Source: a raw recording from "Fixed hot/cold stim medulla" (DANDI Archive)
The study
The authors image neurons in live larval zebrafish by two-photon microscopy while the water flowing past is warmed and cooled, to ask how medulla neurons represent hot and cold. Optical planes were recorded one after another, each in its own run of about the same temperature sequence.

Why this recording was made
It is one plane (index 15) of fish 88, 6 days post fertilisation, nac -/-, Elavl3-H2B:GCaMP6s; it was not chosen for what it shows. The indicator sits in neuronal nuclei: each small spot is a nucleus, brighter when its neuron is active. One grey panel, aimed at the medulla; neighbouring regions may be included, nothing is labelled, and the picture may be rotated or mirrored. Clip 0-1068 s, 171 frames, each a 6.3 s average of 15 raw frames, so faster changes are blurred. Pixels 0.893 µm, field about 400 µm. Fixed contrast, light smoothing, no motion or bleaching correction; the focal plane can drift, and fine speckle is photon noise. Approximate temperatures: 24.8 °C at start; 18.6 at 77 s; 25.2 at 103 s; 30.8 at 161 s; 34 at 215-225 s; 31.8 at 319 s; about 18 at 413-497 s; 25 at 540-626 s; about 32 at 666-741 s; 24.2 at 868 s; 18 at 919-970 s; 29 at 1007-1019 s; 25.2 at 1050 s; 30.3 at end.

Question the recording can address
Does the brightness of any nuclei change with water temperature or its direction of change, and if so when and where?

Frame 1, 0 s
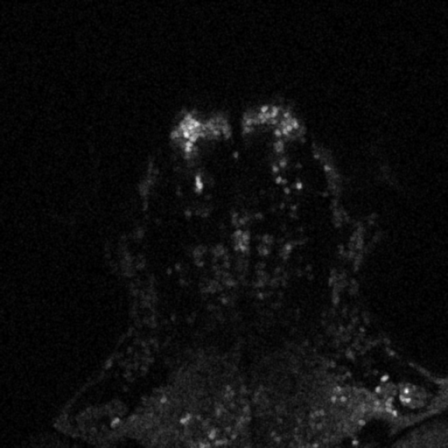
This is the hindbrain of a living larval zebrafish, in which nuclear GCaMP6s reports calcium entering neurons when they fire. From other work, trigeminal and other somatosensory neurons detect skin temperature and send axons into the hindbrain. There, medulla circuits turn that input into signals for temperature level or its direction of change, which help steer swimming. Cooling and warming the water will test which nuclei follow cold, heat or change. The nuclear sensor rises and falls over seconds, and temperature can also alter GCaMP fluorescence directly, so a tissue-wide shift would be weaker evidence than changes confined to particular nuclei.

At about 24.8 °C, before the first cooling, neurons already differ strongly in signal. The brightest are packed in two groups either side of the midline at the narrow end, with sparse bright nuclei beside them. In shallower planes of this fish the brain tapers to the spinal cord at this end and shows midbrain at the other, so these groups are probably caudal medulla. Dimmer clusters flank the midline farther along, between dark spaces that are probably nerve-fibre neuropil. Isolated bright cells also lie in the wide, probably rostral tissue, including a rounded lateral cluster that might be a cranial ganglion. One frame cannot separate ongoing firing from differences in expression or focal depth, so this is a baseline, not yet a thermal response.

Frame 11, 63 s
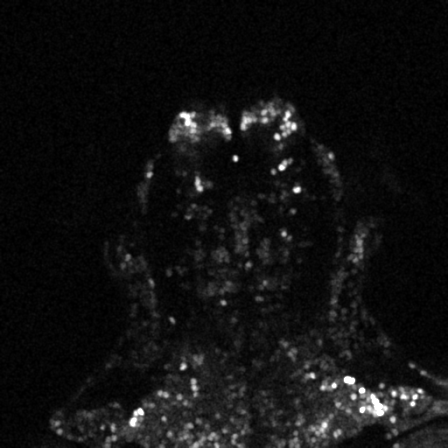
A selective set of neurons becomes more active as the water cools toward 18.6 °C. The clearest recruitment is in the wide tissue. The earliest cells respond by 38 s, when the water has fallen little more than 1 °C, and by 44 s a chain of nuclei along one lateral margin and a smaller group on the opposite side are bright. They stay bright at 50 s, and by 63 s many more nuclei on both sides have joined, while a compact column in one lateral strip has just begun to rise at about 20 °C. Most midline clusters stay dim, so a direct effect of cold on GCaMP cannot easily explain the pattern.

Cold-sensitive input is probably driving these cells, but arousal or attempted swimming could too, and one cooling cannot separate low temperature from falling temperature. Nuclei in the paired end groups and the sparse cells beside them also brighten by 63 s. Evidence there is weaker: the isolated midline neuron had already flared at 31 s and faded before brightening again. A small one-sided cluster among the sparse cells, bright at 19-38 s, dims by 44-50 s as cooling proceeds.

The focal plane shifted before 13 s, so differences from the first frame, including loss of the rounded lateral outline, are not all activity.

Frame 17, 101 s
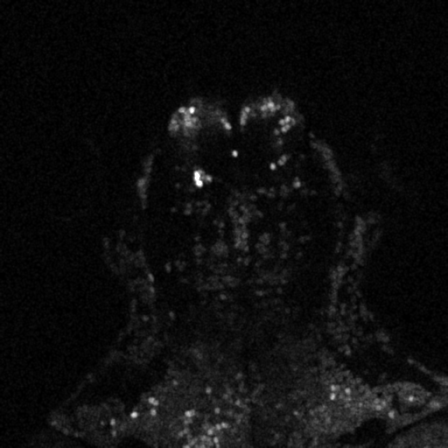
The cold-recruited neurons fall quiet as the water rewarms. Nuclei in the wide tissue stay bright through the coldest point, about 77 s, and are still strong at 82 s. They are clearly dimmer at 88 s, and most have faded by 94-101 s as the water approaches 25 °C. The compact lateral column, which peaks at 75-82 s, fades with them. Sensory drive for cold has probably ended, but slow nuclear calcium decay means a response to falling temperature could also fade like this.

Focus complicates the wide tissue: the rounded lateral outline seen in the first frame returns from 88 s, so some cells probably left the plane. Better evidence comes from the lateral strip and the sparse cells beside the paired end groups, where recognisable nuclei also dim.

The small one-sided cluster among those sparse cells does the opposite, flaring abruptly at 101 s as the water nears 25 °C. Its cells were not silent before: they were bright near 24 °C at 19-38 s, and an elongated pair within the cluster was bright in the cold, whereas a rounder companion was dim until now. The flare could reflect warming, return to the starting range, or spontaneous or movement-related firing. The tissue also shifts during rewarming, but the cluster is brighter than it was in a similar plane before cooling.

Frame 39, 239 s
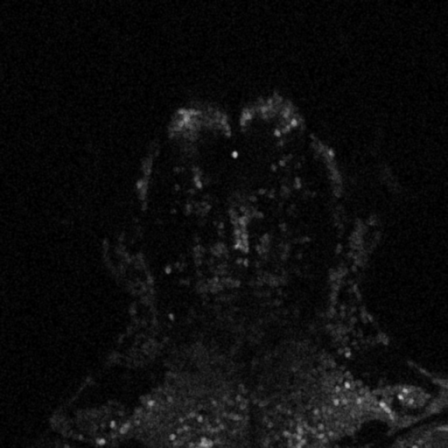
Warming engages several groups of neurons for a time, but none seen here simply tracks heat. The temperature does not climb steadily: it slips to about 24 °C at 135 s, reaches 30.8 at 161 s, falls to 28.7 at 195 s, then climbs to 34. The one-sided cluster that flared at 101 s stays strong at 126-151 s, fades by 170 s and is dim at 182-195 s. Two of its cells brighten briefly at 214 s.

The most synchronous event is a burst at 145-151 s, near 27-28 °C. Nuclei in both lateral strips switch on at 145 s, and by 151 s dozens of lateral wide-tissue nuclei on both sides are bright; most have faded by 157-163 s. Such quick, widespread firing fits a response to warming onset, or arousal or attempted swimming. The strips had dimmed when the cold ended, so they are not purely cold-driven.

Activity then moves to wide-tissue nuclei beside the midline. A few of these roughly triple by 170 s, fall back by 182-195 s as the water cools slightly, rise again at 207-220 s, and decline by 239-245 s although the water stays near 34 °C. Their repeat favours a transient response to warming into the heat over a heat-level signal.

The tissue shifts and changes depth with each ramp, weakening cell-by-cell comparisons, but the central fall from 220 to 239 s occurs within one plane.

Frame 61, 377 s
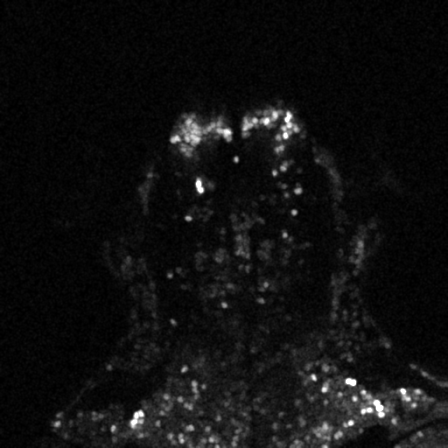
Cooling out of the hot phase recruits many neurons before the water is cold. Little changes from 264 to 308 s, while the water stays near 32-33 °C. Nuclei in the paired end groups and the one-sided cluster then brighten by 333-346 s, and by 352-358 s small groups on both sides of the wide tissue join. By 377 s many more are bright. The water is near 27 °C at 352 s, warmer than the starting baseline, so falling temperature is a better explanation than absolute cold. The leading lateral nuclei are the ones that led the first cooling, which began at about 25 °C without prior heat, so relief from heat is not needed to drive them, though arousal could contribute.

Midline clusters stay dim or fade, which argues against cooling simply restoring GCaMP brightness everywhere. Focus drifts steadily from about 345 s, so some newly visible nuclei may have entered the plane, but lateral nuclei were already brighter at 352 s than in a similar plane at baseline.

The one-sided cluster is not uniform. By 364-377 s an elongated pair within it is intense, as in the first cooling, whereas the rounder companion that dominated during rewarming brightens only to about 346 s and then dims. It therefore contains cells with different thermal responses, although focus may hide some.

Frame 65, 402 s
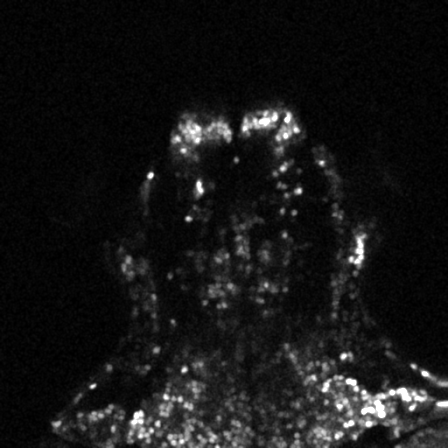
A second wave of neurons joins as cooling continues, once the water passes about 22 °C and falls to near 20 °C. In the lateral strip on one side, a compact column of nuclei, faint at 377 s, begins to brighten at 390 s and is intense by 396-402 s. Its counterpart across the midline rises less, while a single nucleus farther toward the narrow, probably caudal end on that side switches on by 383-396 s. Many more neurons in the wide tissue are active by 402 s.

These cells lag those recruited near 27 °C, so they may need colder water, or may integrate a longer fall. The column also began to rise near 20 °C in the first cooling, after a much shorter fall, which favours a colder threshold. The coming hold near 18 °C will show whether it signals cold itself, because falling-temperature cells should fade. The strips were also bright during warming, so arousal or movement remains possible.

Midline clusters now brighten modestly, which weakens the earlier argument against a general cold effect on GCaMP. However, the one-sided cluster stays level and the isolated midline neuron dips, so activity is not simply rising everywhere. The plane is nearly constant from 377 to 402 s, so focus does not explain the column's rise.

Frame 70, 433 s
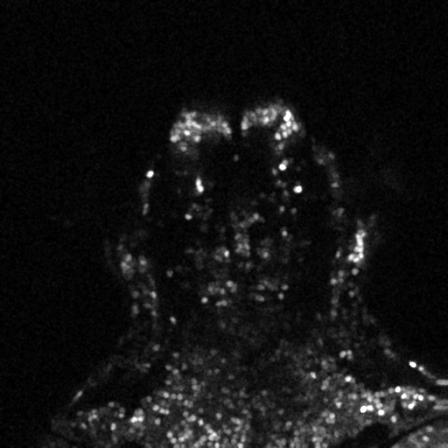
Much of the cold-recruited population passes its peak as the fall in temperature ends, so its drive probably depends on cooling itself or adapts quickly to cold. Neurons across the wide tissue and lateral strips, with the midline clusters, are generally brightest at about 408 s. Wide-tissue nuclei then fade from 415 s and are much dimmer by 433 s, although the water has been near 18 °C since about 413 s.

The compact lateral column declines more slowly: it peaks at 408-415 s and is still bright at 433 s. It may carry a longer-lasting cold signal, but slow nuclear calcium clearance could also prolong it. Two sparse neurons behind the end group on the same side instead brighten from 421 to 433 s, which may be a delayed cold response or spontaneous firing.

The rounded lateral outline is clearer by 433 s, so a focus change contributes to the wide-tissue loss. Fading was already under way by 415-421 s, however, and the opposite changes argue against a uniform effect of cold on GCaMP.

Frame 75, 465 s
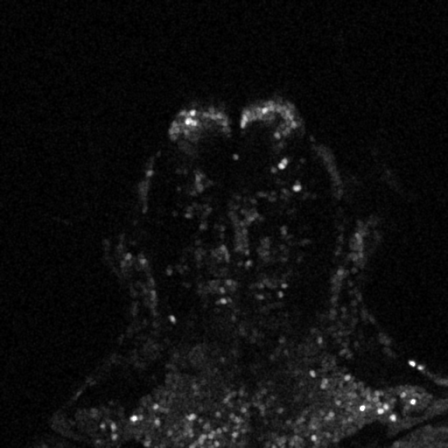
Most of the cold-recruited population adapts, falling quiet although the water stays near 18 °C, so these neurons do not signal constant low temperature at a steady level. The compact lateral column is still bright at 440 s, dims through 446-452 s and is faint by 465 s. This weakens the earlier suggestion of a lasting cold signal: its response outlasts the cooling but is not sustained. Gradually declining firing, prolonged by slow nuclear calcium clearance, could produce that tail. The single nucleus near the narrow end across the midline also fades, as do many wide-tissue neurons.

A minority behaves differently. The sparse neurons beside the end group dim only modestly, and a nucleus on the thin lateral margin beside the wide tissue, which reached full brightness at about 427 s, has scarcely declined at 465 s. Some scattered wide-tissue and midline nuclei also remain well above their warm-water level. These are candidates for sustained or very slowly adapting cold activity, though ongoing spontaneous firing is possible; rewarming will test this. The isolated midline neuron brightens slightly.

Focus drifts slowly back during this interval and may contribute to the wide-tissue loss, but the column fades progressively within a region that remains recognisable.

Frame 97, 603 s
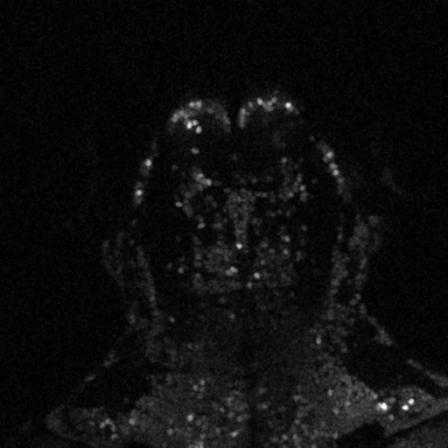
The neurons still active in steady cold switch off as the water rewarms. Through 484-496 s, still near 18 °C, most recruited cells keep to their low level; the lateral wide tissue brightens only slightly at 484-490 s and a few midline nuclei briefly flare, probably spontaneous or movement-related firing rather than a renewed cold response.

The sparse neurons beside the end group hold their level to about 509-515 s and are much dimmer by 521-528 s, near 22-23 °C. The bright nucleus on the lateral margin declines from about 484 s, before rewarming, and is lost by 521 s. Several scattered midline and wide-tissue nuclei fall over the same period. Much of this loss occurs before the plane changes appreciably, after about 520 s, so it is better evidence for a cold-dependent signal than the later disappearance alone.

In the one-sided cluster, the companion that flared in the first rewarming switches on at 534 s, peaks at 540 s near 25 °C and weakens by 559 s. It has now twice activated during rewarming from cold, although the tissue also shifts in the same way each time.

From 559 to 603 s, at a steady 25 °C, the pattern changes little apart from a few midline nuclei fading, and the wide tissue stays comparatively quiet while several lateral-strip nuclei remain lit.

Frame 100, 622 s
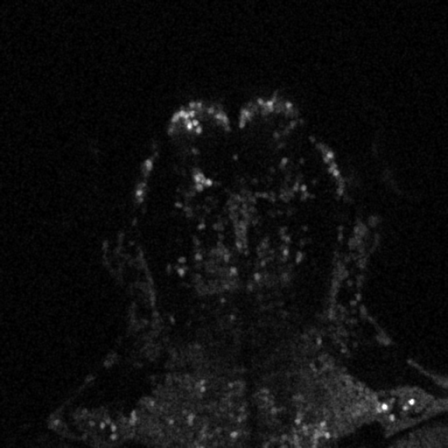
Some neurons change activity while the water is nominally still at 25 °C, so not all of the firing here is driven by temperature. The one-sided cluster near the paired end groups, probably the cells that flared at 101 s, brightens at 609 s and stays bright at 616-622 s. Over the same steps, more nuclei in the end group on the same side join.

Warming is due to start near 626 s, and temperatures are approximate, so a very early warming response is possible. A spontaneous or movement-related bout fits at least as well, and weakens the earlier link between this cluster's flares and rewarming.

A bright nucleus at the tip of the midline column fades between 609 and 616 s, while a few nuclei brighten in the wide tissue, mainly near the edge of the field. The plane has been drifting gradually since about 590 s, so some of the cluster's rise may be cells coming back into focus.

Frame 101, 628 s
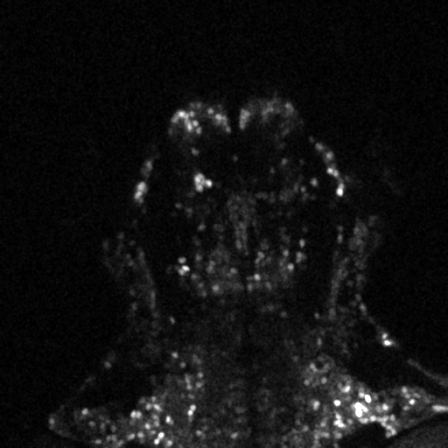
Many neurons in the wide tissue become active together on both sides, just as the water starts warming from 25 °C. Within a single 6.3 s step, dozens of nuclei there go from faint to bright, most strongly in the lateral part opposite the one-sided cluster, while the tissue near the midline stays dim. A pair of nuclei on the adjoining margin also switches on, and nuclei in both strips flanking the paired end groups brighten. The one-sided cluster becomes brighter still.

The water can have warmed by at most about 2 °C, so a sustained heat signal is unlikely. The nuclei recruited are largely the same as in the burst at 151 s, which also came during a warming from near 25 °C, and their pattern bears little resemblance to the cold-recruited one. A repeatable response to warming onset, or a stereotyped bout of arousal or attempted swimming, therefore fits better than chance firing of unrelated cells.

The plane barely changes in this step, so focus cannot account for the burst. Midline clusters brighten only modestly, which argues against uniform brightening.

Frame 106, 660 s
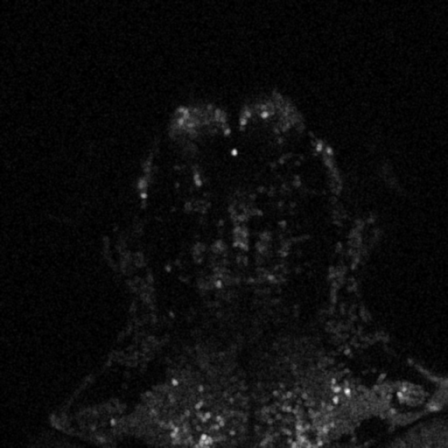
Warming shifts activity in the wide tissue from its lateral parts toward the midline. The lateral burst at 628 s is brief: it is still strong at 635 s but has largely faded by 641 s, as has the pair on the adjoining margin. Such quick loss during warming fits a short bout of arousal or movement, or a response only to warming onset, better than a heat-level signal.

From 641-647 s, near 29-30 °C, nuclei on both sides of the midline, near the probably rostral edge of the wide tissue, are brighter, and they are strongest at 653-660 s, at about 32 °C. The same cells rose in the two warming steps at 170 and 214 s, so this is probably a repeatable, warming-related population.

The one-sided cluster stays bright through 647 s, then fades by 660 s, again going quiet partway through warming. At 653 s the isolated midline neuron flares in a single step together with nuclei in both lateral strips, while a lone nucleus to one side of the midline is bright at 647-653 s. A focus shift at 653 s clouds these changes, but the central rise began earlier.

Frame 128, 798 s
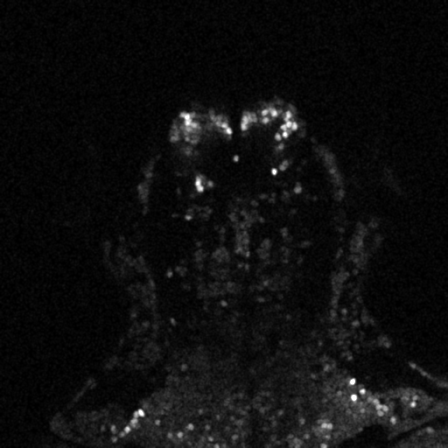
Falling temperature again recruits neurons while the water is still warm. In the hold near 32 °C, the wide tissue near the midline declines from 666 s, quietens by 685-697 s and stays quiet at 729 s, so its warming-related activity is not a sustained heat signal. Once cooling begins at about 741 s, the paired end groups strengthen slightly by 754-773 s and strongly by 798 s. Water is near 29 °C at 773 s and 26 °C at 798 s. The one-sided cluster and a nucleus across the midline follow a similar course, and short chains in both lateral parts of the wide tissue become intense.

These are largely the same nuclei as in the earlier exit from heat, now during somewhat slower cooling. Because the leading lateral cells also fired when the first cooling began near 25 °C, sensitivity to falling temperature is favoured over relief from heat, though arousal could still contribute. Midline clusters do not brighten, arguing against a general recovery of GCaMP fluorescence.

One nucleus in each lateral strip stays bright through much of the hot hold but is lost by 798 s. Neither is convincingly heat-driven: the more constant one was also bright near 25 °C and during the first cooling, the other fluctuates, and both may have left focus.

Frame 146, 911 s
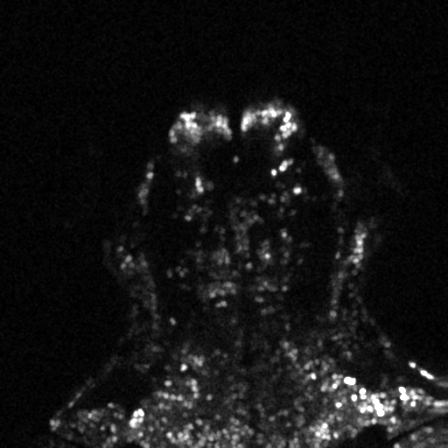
Cooling recruits neurons again as soon as it resumes. The lateral chains, intense at 798-811 s, weaken from 817 to 854 s. The water is then almost level, drifting only from 25.4 to 24.2 °C between 807 and 868 s, so the loss is what neurons sensitive to the rate of cooling would show, with adaptation as an alternative; a few lateral nuclei persist. When cooling speeds up at 868 s, one of the leading lateral nuclei flares within a single step, by 873 s and near 24 °C. Many more join on both sides by 892 s, and dozens are intense by 911 s, near 19 °C. Their return without intervening heat argues against relief from heat as the only cause.

The compact lateral column lags again, rising slightly at 892-898 s and strongly by 911 s, as does a single nucleus in the opposite strip. The column starts near 21-22 °C, much as before, although this fast fall has lasted only about half a minute, against more than a minute in the previous cooling. That favours a colder threshold over integrating the fall, with arousal as an alternative.

Midline clusters also brighten by 911 s, so cold may raise GCaMP fluorescence somewhat, and a small focus shift may reveal extra nuclei. The isolated midline neuron dims, however, and the one-sided cluster stays no brighter than at 798 s.

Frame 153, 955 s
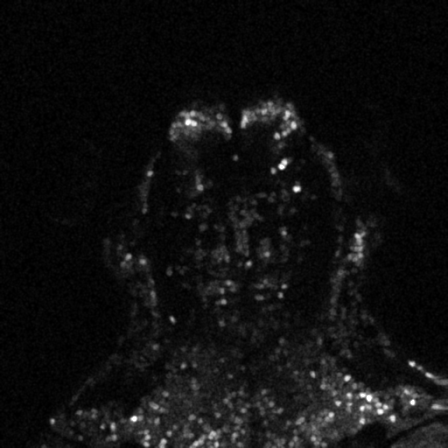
Most cold-recruited neurons pass their peak just as the fall in temperature ends, then quieten in steady cold, as they did in the previous cold phase. Wide-tissue nuclei are strongest at 917 s, begin fading by 924-930 s and are much dimmer by 942-955 s, with the water near 18 °C from about 919 s. The compact lateral column again lags slightly, staying intense to 930 s before declining to a partial level at 955 s. Falling-temperature drive or rapid adaptation probably explains both, with nuclear calcium clearance stretching the tail. The rounded lateral outline persists throughout and the plane changes little, so focus drift is a weaker explanation than before.

Midline clusters and the one-sided cluster also fade. Their loss at constant temperature argues that the earlier midline rise was not simply cold brightening GCaMP.

The sparse nuclei beside the opposite end group, probably including the pair that persisted in the previous cold hold and dimmed on rewarming, remain bright at 955 s. The nucleus on the lateral margin also stays near full brightness through 949 s. That repetition strengthens their candidacy for sustained or slowly adapting cold signalling.

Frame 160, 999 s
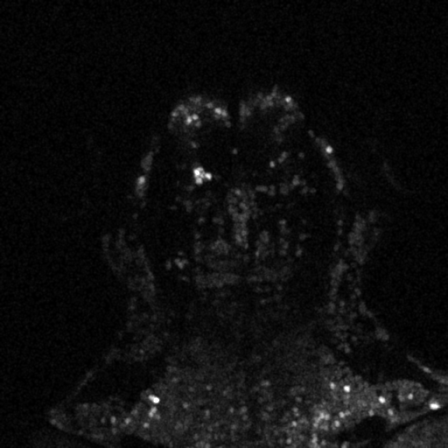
Rewarming quiets the neurons still active in the cold and switches on the one-sided cluster. During the hold, the end group opposite that cluster brightens at 961-967 s and much lateral wide-tissue activity persists, so drive had not disappeared. Once warming starts near 970 s, the wide tissue and compact lateral column are dimmer by 980 s and mostly faint by 993 s, apart from scattered nuclei.

The sparse pair beside the end group stays bright through 967 s, dims from 980 s and is nearly lost by 999 s. This fall, which begins before the focus shift seen by 993-999 s, repeats that of the previous rewarming and is what sustained cold cells should show. The nucleus on the lateral margin instead fades by 961-968 s, while the water is still near 18 °C, so it adapts slowly and does not report constant cold.

The one-sided cluster strengthens slightly at 986 s and is intense at 993-999 s, near 24-26 °C. It has now flared at similar temperatures in all three rewarmings from cold, making chance bouts less likely. The tissue shifts the same way in each rewarming, so focus may exaggerate the flares. Firing at steady 25 °C, and of an elongated pair within it during cooling, argues against a pure warming signal for the cluster as a whole; return from cold or arousal may contribute.

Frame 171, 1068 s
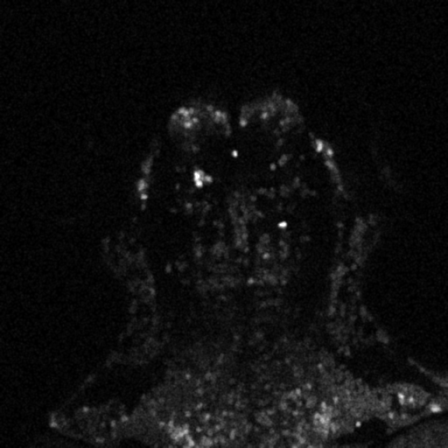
The final warming re-engages neurons that had quietened partway through the previous one. The one-sided cluster dims by 1011-1024 s, as the water levels off near 29 °C, in much the same plane as at 999 s. It is faint at 1043 s, partly recovers by 1049-1055 s, as the water reaches 25 °C, and is intense at 1068 s. Firing early in warming and then fading now recurs, although recovery near 25 °C suggests a return to this range, spontaneous bouts or arousal may contribute.

In the wide tissue, the brief cooling from 29 to 25 °C recruits no lateral chains, unlike the larger coolings. Prior heat alone is therefore not sufficient, and it was not necessary in the first cooling; these cells may have been out of the plane, which differs at 1030-1049 s.

Groups flanking the midline at the probably rostral edge double modestly at 1012-1018 s, near 29 °C, subside as the water cools, and brighten more strongly by 1068 s, at about 30 °C. The same cells rose at 170, 214 and 653 s, so this is a recurring response to warming into the heat.

The isolated midline neuron, a lone nucleus to one side and lateral-strip nuclei also flare at 1068 s. They were active together at 653 s too, again as the water passed 30 °C, which suggests a recurring state, thermal or arousal-related, more than isolated chance firing.

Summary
In this larval hindbrain, calcium entering firing neurons brightens nuclear GCaMP6s. Thermal input, known from other work to reach medulla circuits, is probably what recruits several populations here. Shallower planes of this fish show the cord at the narrow end, so the wide tissue is probably rostral.

Each cooling activates lateral wide-tissue nuclei on both sides within the first few degrees of fall: from about 25 °C (38-63 s), out of heat (352-377 s, 773-798 s), and again when cooling resumes (873 s) after they had quietened on a near-plateau. A compact lateral column joins only near 20-22 °C (63, 390, 892-898 s). Most of these cells fade in steady cold (415-465 s, 924-955 s). A minority persists longer, then falls on rewarming.

Warming brings two kinds of event. Brief lateral bursts at 151 and 628 s engage nearly the same nuclei. Cells near the midline of the wide tissue then rise as water passes roughly 29-32 °C (170, 214, 653, 1068 s), and fade in steady heat or on cooling. A one-sided caudal cluster flares in each rewarming from cold. The tissue shifts with every ramp, limiting tracking of single cells.

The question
Yes for groups of nuclei, with limits for single cells. The clearest are lateral wide-tissue nuclei. One fires in every large cooling from 38 s, goes quiet by 842 s when the water is almost level, and refires at 873 s within one step of renewed cooling. That favours the rate of cooling over absolute cold or relief from heat. The column (402, 911 s) probably needs colder water. Central cells (170, 214, 653, 1068 s) respond transiently to warming into the heat, although several are also briefly active at the coldest peaks (408, 917 s). No sustained heat cells are established. About 20 of some 460 measured nuclei were more than twice as bright in both cold holds as near 24.5 °C in a similar plane; the sparse pair is an example (967-999 s), while some others adapt slowly. The three cold peaks recur in two other planes of this fish and in a second fish, but barely in a third. The main confound is that tissue position and depth follow the direction of temperature change, with a lag of about 20 s. Slow nuclear calcium and unmeasured movement leave coding and cell identity unsettled.

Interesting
1. The one-sided cluster is mixed: an elongated pair is bright during cooling (75, 377 s), while a rounder companion flares in rewarming (107, 540, 993 s) and is dim in the cold. Neighbouring cells may signal opposite directions. Confidence is moderate, because the plane also moves in opposite directions and the cluster fires near 25 °C (616 s). Its sidedness could reflect a tilted plane. Volumetric imaging with randomised steps would test this.

2. Lateral cells and the column may divide cooling into rate and colder-level stages. The column's onset temperature is similar after fast falls lasting about half a minute to more than a minute (63, 390, 892 s), which argues against simple integration. Confidence is moderate for the order and low for the cause. Ramps varying starting temperature, size and rate would separate these.

3. The bursts at 151 and 628 s are almost the same ensemble, distinct from the cold pattern, and both come while water warms from near 25 °C. They could be a warming-onset signal or a swim attempt. Two other planes of this fish show no comparable field-wide burst, so a bout is plausible. Tail tracking and repeated warmings would decide.

